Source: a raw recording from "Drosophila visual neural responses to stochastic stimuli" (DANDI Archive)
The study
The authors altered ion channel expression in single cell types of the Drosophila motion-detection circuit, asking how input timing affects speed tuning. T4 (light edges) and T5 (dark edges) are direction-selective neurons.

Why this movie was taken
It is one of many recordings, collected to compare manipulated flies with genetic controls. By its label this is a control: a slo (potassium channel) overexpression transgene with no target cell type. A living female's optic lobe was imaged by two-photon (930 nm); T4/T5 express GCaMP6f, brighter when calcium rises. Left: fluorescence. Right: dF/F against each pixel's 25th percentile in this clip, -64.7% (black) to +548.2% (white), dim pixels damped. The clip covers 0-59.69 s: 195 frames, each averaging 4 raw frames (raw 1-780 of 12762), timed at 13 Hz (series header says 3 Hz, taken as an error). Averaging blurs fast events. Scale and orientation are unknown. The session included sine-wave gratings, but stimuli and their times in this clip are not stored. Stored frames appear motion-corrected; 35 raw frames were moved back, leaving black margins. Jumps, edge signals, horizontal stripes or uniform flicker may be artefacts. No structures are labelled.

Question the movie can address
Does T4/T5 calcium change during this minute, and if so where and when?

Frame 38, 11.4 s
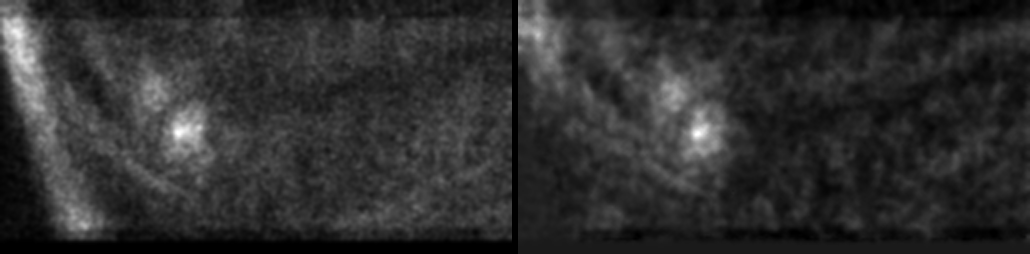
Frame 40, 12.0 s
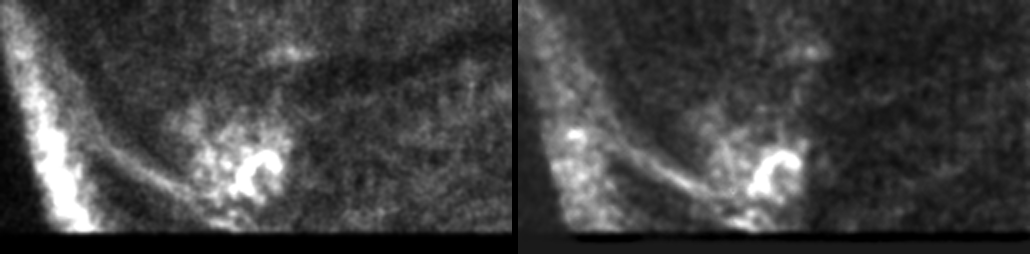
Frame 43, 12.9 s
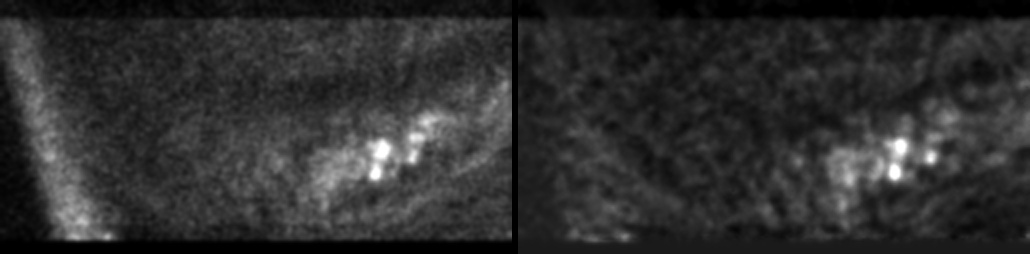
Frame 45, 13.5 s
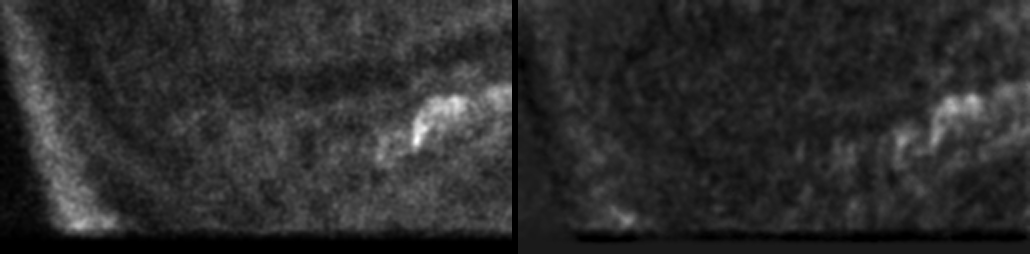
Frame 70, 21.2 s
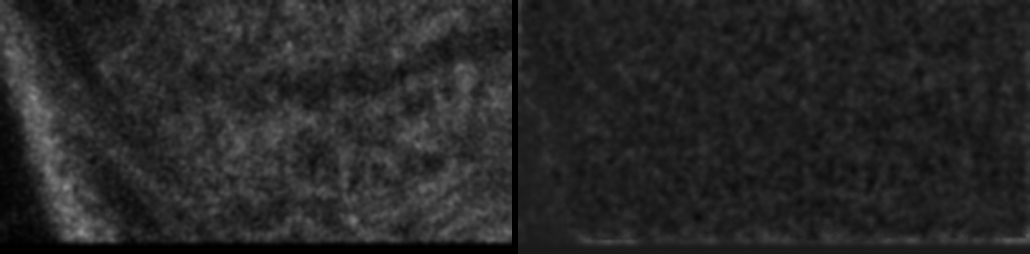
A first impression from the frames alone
Strip answers alternate waves, in both directions. The strip rises strongly in the first (outward) and third (inward) waves but stays near rest in the second and fourth, although the neuropil is strongly active in all four. The strip therefore appears selective for something other than direction. A dendritic layer of one class holds all four direction subtypes side by side, so it could follow both directions yet answer only light or only dark edges, while lobula plate terminals of T4 and T5 together would answer all four. That would predict the order A outward, B outward, A inward, B inward for two contrasts A and B. Strip identity and stimulus contrast are inference. Brain movement was present in wave 2 without a strip rise, so movement does not explain the pattern.

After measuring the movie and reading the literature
Strip answers light edges in both directions
In one fly, a bright strip lit up when the screen was getting brighter, whichever way the pattern moved, and stayed near rest when it was getting darker, as expected if it is the dendrite layer of the light-edge motion cells.

What could not be tested comes first: there is no stimulus log, no anatomical label, no later trial, and no second fly with both a usable strip and waves (0 of 5 clean replications). The strip result is one fly and four strong waves.

T4 and T5 cells divide moving edges by contrast: T4 answers light edges, T5 dark ones. Their dendrites lie apart, T4 in medulla layer 10 and T5 in lobula layer 1, while both send axons to the lobula plate, layered by direction. A plane cutting a T4 dendrite layer and the lobula plate should show one region that follows contrast and another that follows all edges.

That is what this control fly shows. Two waves cross the neuropil outward, then two inward. The strip rises in the first and third (dF/F 1.96, 1.42) and stays near rest in the second and fourth (0.08, -0.01; quiet SD 0.058), although neuropil dF/F there is 1.31 and 1.69. Wave 4 is the clean negative, with shifts of at most 2 pixels; wave 2 moved, and small parts of the strip reached 0.32. Strip activity travels in opposite orders in its two waves, less cleanly in wave 3. The oblique fibre is convincing only in wave 1.

The first reader guessed at contrast; it can be recovered. Light in dark pixels outside the tissue steps up around waves 1 and 3 and down around 2 and 4, and does the same in a fly without clear waves, where it changes by +16.9, -13.1, +14.7 and -17.3 in the wave windows. Three other flies show the same four directions at the same times, 12 of 12 waves, two of them weak. So the order is brightening outward, darkening outward, brightening inward, darkening inward. The strip rises in 3 of 3 brightening periods and 0 of 2 darkening ones. It is not stray light itself: it gains about a thousand raw units against tens outside, and falls back while the screen stays bright.

The best account, at about 85%, is the T4 dendrite layer responding to light edges. Seen: the dissociation and the luminance order. Inferred: that the waves are edges and the strip is layer 10.

The finding is real but ordinary. T4's light-edge selectivity and layer 10 dendrites are established, and medulla and lobula dendrites have been imaged to separate T4 from T5. The source paper could not be opened. One small open point is the near-synchronous strip rise at brightening, which an unlogged stimulus could explain.

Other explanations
(a) Movement or focus change: for, waves 1 and 3 carry shifts of about 10 px and main's own dark trace is disturbed by movement within wave 2; against, wave 2 moved more with a mean peak of only 0.08, the 58 s rise had at most 3 px, and the strip travels in opposite orders in waves 1 and 3. About 4%.
(b) Stray light: for, same sign as luminance; against, the strip gains about 1,100 and 900 raw units while outside pixels change by tens, and it falls back while the screen stays bright. About 1%.
(c) T5 dendrites (lobula layer 1): same logic, but T5 prefers dark edges (PMC7069908). About 2%.
(d) Chance, adaptation or behavioural state: for, one fly and two strong waves per contrast; against, match in 5 of 5 luminance periods. About 4%.
(e) Retinotopy, the dark edges not reaching the strip's visual field: against, all four waves cross largely the same neuropil columns; not excluded. About 3%.
(f) A different ON-responding T4 compartment than layer 10. About 1%.

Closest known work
Nearest: PMC5737883 (opened in passages): two-photon calcium imaging averaged over medulla dendrites for T4 and lobula dendrites for T5. Same: dendritic neuropil position separates the two classes. Differs: upward-tuned subtype c only, phi/reverse-phi stimuli.
PMC7069908 (opened in passages): review of Maisak et al. 2013; T4 from medulla layer 10 responds strongly to ON edges with little or no OFF response, T5 the reverse; lobula plate layers by direction. Predicts this result. Differs: no passage seen on the bulk layer answering opposite directions.
PMC6361130 (opened in passages): T4 dendrites only in M10, T5 only in Lo1; anatomy only.
PMC5582866 (opened in passages): T4/T5 subtypes and direction-tuned layers.
PMC5047565 (opened in passages): lobula plate terminals with gratings; no polarity or dendrite layer.
PMC8371135 (opened in passages): direction selectivity arises in T4/T5 dendrites, ON and OFF respectively.
Left as new: nothing of principle; only this example of both directions in one strip.

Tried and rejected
Fixed-position strip mean gave the same alternation but fell to 351 in wave 2 through sideways movement; replaced by a row-wise maximum. Library phase correlation failed on an argument; replaced by a correlation search. Plain correlation of x with peak time in the other movies was weak (other4 0.28, 0.59, -0.81, -0.09; other6 0.50, 0.32, -0.14, -0.46; other5 wave 4 not measurable), because static spots and flashes dominate peaks; the sheared-line test removes them and recovers all 12 signs. That test also gives p = 0.005 for one near-zero score in other2 (0.04/0.07), so p alone is not used: effect size is. In other6 the strip corner rose 2.01, 1.59, 1.74, 1.16-fold and the fibre 2.53, 1.62, 1.97, 1.14-fold, against 2.00, 1.42, 1.53, 1.11 in neighbouring tissue: weak. An apparent fibre in wave 2 (463 against median 256) shrank to dF/F 0.10 after registration. The other5 dark trace is movement-dominated (r = 0.20 with other3), so its luminance was not used.
Processing: the row-wise maximum and 4-frame averaging blur timing (frame 0.31 s) but cannot create a rise in two waves and not in others; the same measure applies to all. The clip is 780 of 12762 raw frames, so later trials are untested. Depth projection is not involved, as far as the record says.

